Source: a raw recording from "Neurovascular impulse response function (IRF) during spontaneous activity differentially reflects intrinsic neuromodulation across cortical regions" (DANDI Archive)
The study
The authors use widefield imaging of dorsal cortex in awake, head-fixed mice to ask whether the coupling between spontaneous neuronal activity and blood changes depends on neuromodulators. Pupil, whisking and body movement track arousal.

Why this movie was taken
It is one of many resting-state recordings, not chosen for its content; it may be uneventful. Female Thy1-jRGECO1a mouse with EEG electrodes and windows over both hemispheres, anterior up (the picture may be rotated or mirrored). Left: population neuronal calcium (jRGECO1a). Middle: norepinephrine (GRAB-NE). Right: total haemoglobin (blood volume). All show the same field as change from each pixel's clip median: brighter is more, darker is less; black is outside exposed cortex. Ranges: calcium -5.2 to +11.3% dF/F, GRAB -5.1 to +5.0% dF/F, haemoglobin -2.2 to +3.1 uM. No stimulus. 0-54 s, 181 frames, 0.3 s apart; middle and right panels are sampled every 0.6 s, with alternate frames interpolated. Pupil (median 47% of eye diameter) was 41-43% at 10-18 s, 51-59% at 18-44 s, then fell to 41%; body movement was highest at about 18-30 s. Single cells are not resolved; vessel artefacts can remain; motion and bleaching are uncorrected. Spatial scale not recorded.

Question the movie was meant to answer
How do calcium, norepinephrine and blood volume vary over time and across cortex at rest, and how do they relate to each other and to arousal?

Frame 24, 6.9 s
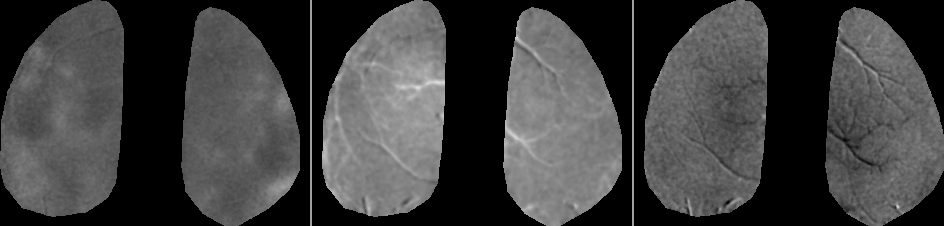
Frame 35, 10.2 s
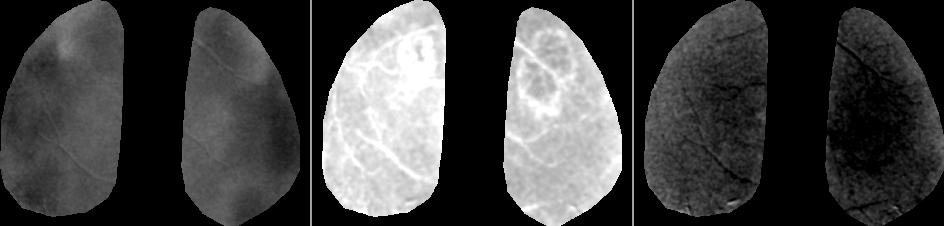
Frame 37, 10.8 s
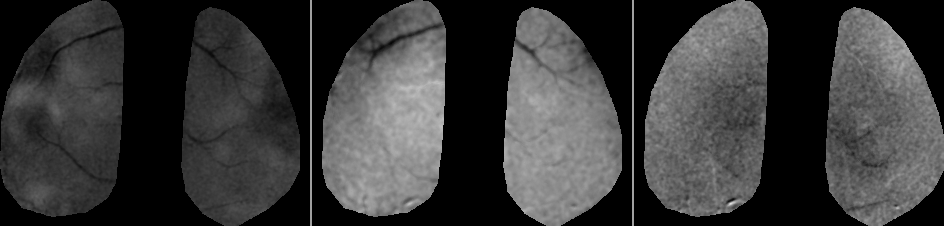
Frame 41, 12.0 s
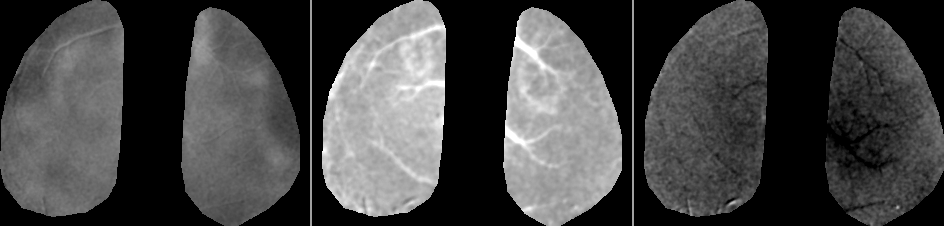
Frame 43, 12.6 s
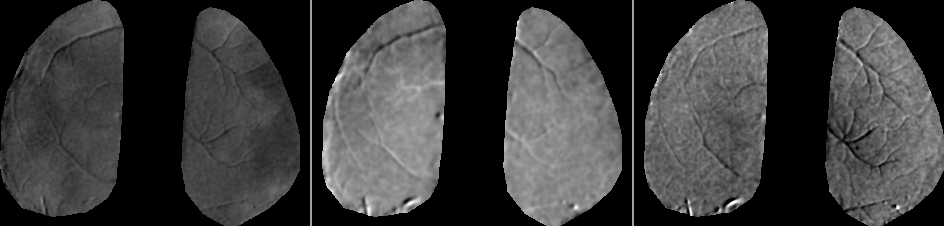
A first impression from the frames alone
Brain or image displacement seems to recur about every 6 s through quiet and moving periods, like a clock. Seen: the medial-margin feature is bright, with vessel relief, near 3.0, 9.0, 15.3, 27.3-27.6, 33.6 and 46.2 s and again at 52.2 s. It is weak near 21.6 and 39.9 s. It takes the opposite polarity near 6.0, 12.3, 18.3, 24.6, 30.3, 36.9, 42.9 and 49.2 s, and is close to neutral in many frames between. This is about eight cycles of roughly 6.1-6.2 s, and most off-grid frames (6.9, 10.8, 17.7, 23.7 s) fit the same phase. The notes treated each relief as a separate small movement. Inference: phase this stable across rest, running and constriction argues against voluntary movement, and also against breathing unless its rate was very constant. An aliased vibration or acquisition beat, or less likely a real slow brain motion, fits better. It would inject a fixed-frequency error into all three signals.

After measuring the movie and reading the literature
Clock-like image shake is probably equipment vibration
The whole brain image sways about every 6.2 seconds, with fainter fixed rhythms that also appear, at slightly different rates, in a second mouse, which points to vibrating equipment rather than to the animals, although the source itself was not seen.

What could not be tested comes first: I had no raw frames, no full-rate accelerometer and no empty-rig recording, so the source of the shake is inferred.

What is seen is firm. The reader's six-second flip of vessel edges and of the left medial mark is real. The largest component of fine relief is a motion dipole in 3 of 3 panels, an almost pure 0.162 Hz sinusoid with R2 about 0.8 against a surrogate maximum of 0.55 and steady phase. All 16 times listed as bright or opposite have the stated sign. The shift has one direction in 4 of 4 quadrants of two windows, and a mirrored template explains nothing, so the picture moves as a whole. A small quadrature part makes the path slightly elliptical.

Three weaker lines, at 0.44, 0.825 and 0.97 Hz, also move the whole field. The same mouse has all four in its other run. A second mouse has 0.145 Hz in one of two runs and lines near 0.42 and 0.96 Hz in both, but not 0.825. In total 4 of 6 movies and 2 of 4 mice show them. Two other mice do not, and injected lines of the second mouse's strength would have been found there. The shared lines differ by up to 0.026 Hz between mice; three random lines would match this well with probability 0.002, judged after the fact. I read this as equipment, at about 80%.

The clip keeps every third or sixth frame of 10 Hz maps, and that excerpting could itself make a slow line out of faster motion, breathing near 3.2 or 3.5 Hz included. Interpolation and median subtraction could not: calcium is truly sampled every 0.3 s and agrees. A companion instrument exposes colours in sequence, so such breathing should lag 29-86 degrees between channels; I find about 1 and 5 degrees here, and up to 18 in the second mouse. But corrected maps mix exposures, which weakens this test. Aliased vibration near a multiple of 20 Hz and true sub-hertz swing of the apparatus both remain; I lean to the alias at about 55%.

Reach is limited and measured in one movie. About 5% of GRAB and 10% of haemoglobin pixels have over a fifth of their variance at the line; hemisphere averages do not carry it detectably. Inter-signal correlations change by 0.04-0.07 at the worst edges.

The record does not mention it; the study's paper was not found. The nearest paper opened, PMC6230988, shows aliased breathing in rat fMRI; PMC10857430 shows fan-driven camera displacement. What is left is a file-specific artefact worth a registration step, not new biology.

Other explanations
1. Aliased breathing (about 8%). For: every 3rd/6th-frame sampling would fold 3.17 or 3.5 Hz to 0.163 Hz in all panels. Against: rate would need to hold within about 0.01 Hz for 54 s across an arousal change (inference); channel phases; similar lines in 2 mice. Not excluded outright, because mixing weakens the phase test.
2. Aliased heartbeat (about 1%). Against: same arguments.
3. Real slow brain or vasomotion-driven motion (about 7%). For: phases allow true 0.16 Hz; the six-second line is strong in only one mouse. Against: same shift in both windows and in marks at the window edge, no harmonics, other lines.
4. Voluntary or postural movement (about 3%). Against: no body or whisking line, phase unbroken at 18-30 s. Weak test: 2 s means, and detrended body has R2 0.16.
5. Real slow equipment swing, such as table or thermal cycle (about 25%, inside the equipment total). For: channel phases fit it as well as an alias. Against: needs four separate sub-Hz rhythms.
6. Display, interpolation or median subtraction (about 1%). Against: calcium has a real sample every 0.3 s; its trace matches GRAB and HbT on real samples, r 0.98.

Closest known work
Nearest: PMC6230988 (opened, passages): breathing aliased into slow oscillations of rat fMRI, narrowed when ventilated. Same: a fast periodic source folds into the resting band as a line. Differs: fMRI, anaesthetised rats, B0 offsets; here phases and similar lines in two mice argue against breathing.
PMC11177117 (opened, passages and image-processing section): imaging system of this design. Same: wavelengths, 10 Hz cycle, accelerometer. Differs: no periodic displacement in the passages read.
PMC10857430 (opened, passages): fan cooling displaces an Andor camera more than water cooling. Same: a possible source. Differs: astronomy CCD, no alias lines, no animal.
Left as new: only that this artefact is present in these files, its lines, and which pixels it reaches.

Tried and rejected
Line in accelerometer, whisking, pupil: absent, weak test. Harmonics: none. Hemisphere means: R2 <=0.02. One machine fundamental for all lines: shifts between runs not in a constant ratio (inference). The first surrogate, a maximum over ten components, did not pass mouse 335's lines, nor 872's 0.155 Hz line alone in its third component; per-component surrogates and shuffles did. Those components were chosen after seeing the spectra; for mouse 335 their statistic (0.72, 0.42) exceeds the shuffle maximum (0.12, 0.16), while in the main movie it only just does (0.142 against 0.134). Two phase estimates for C-H differ, 1.4 (bootstrap) and 5.3 deg.

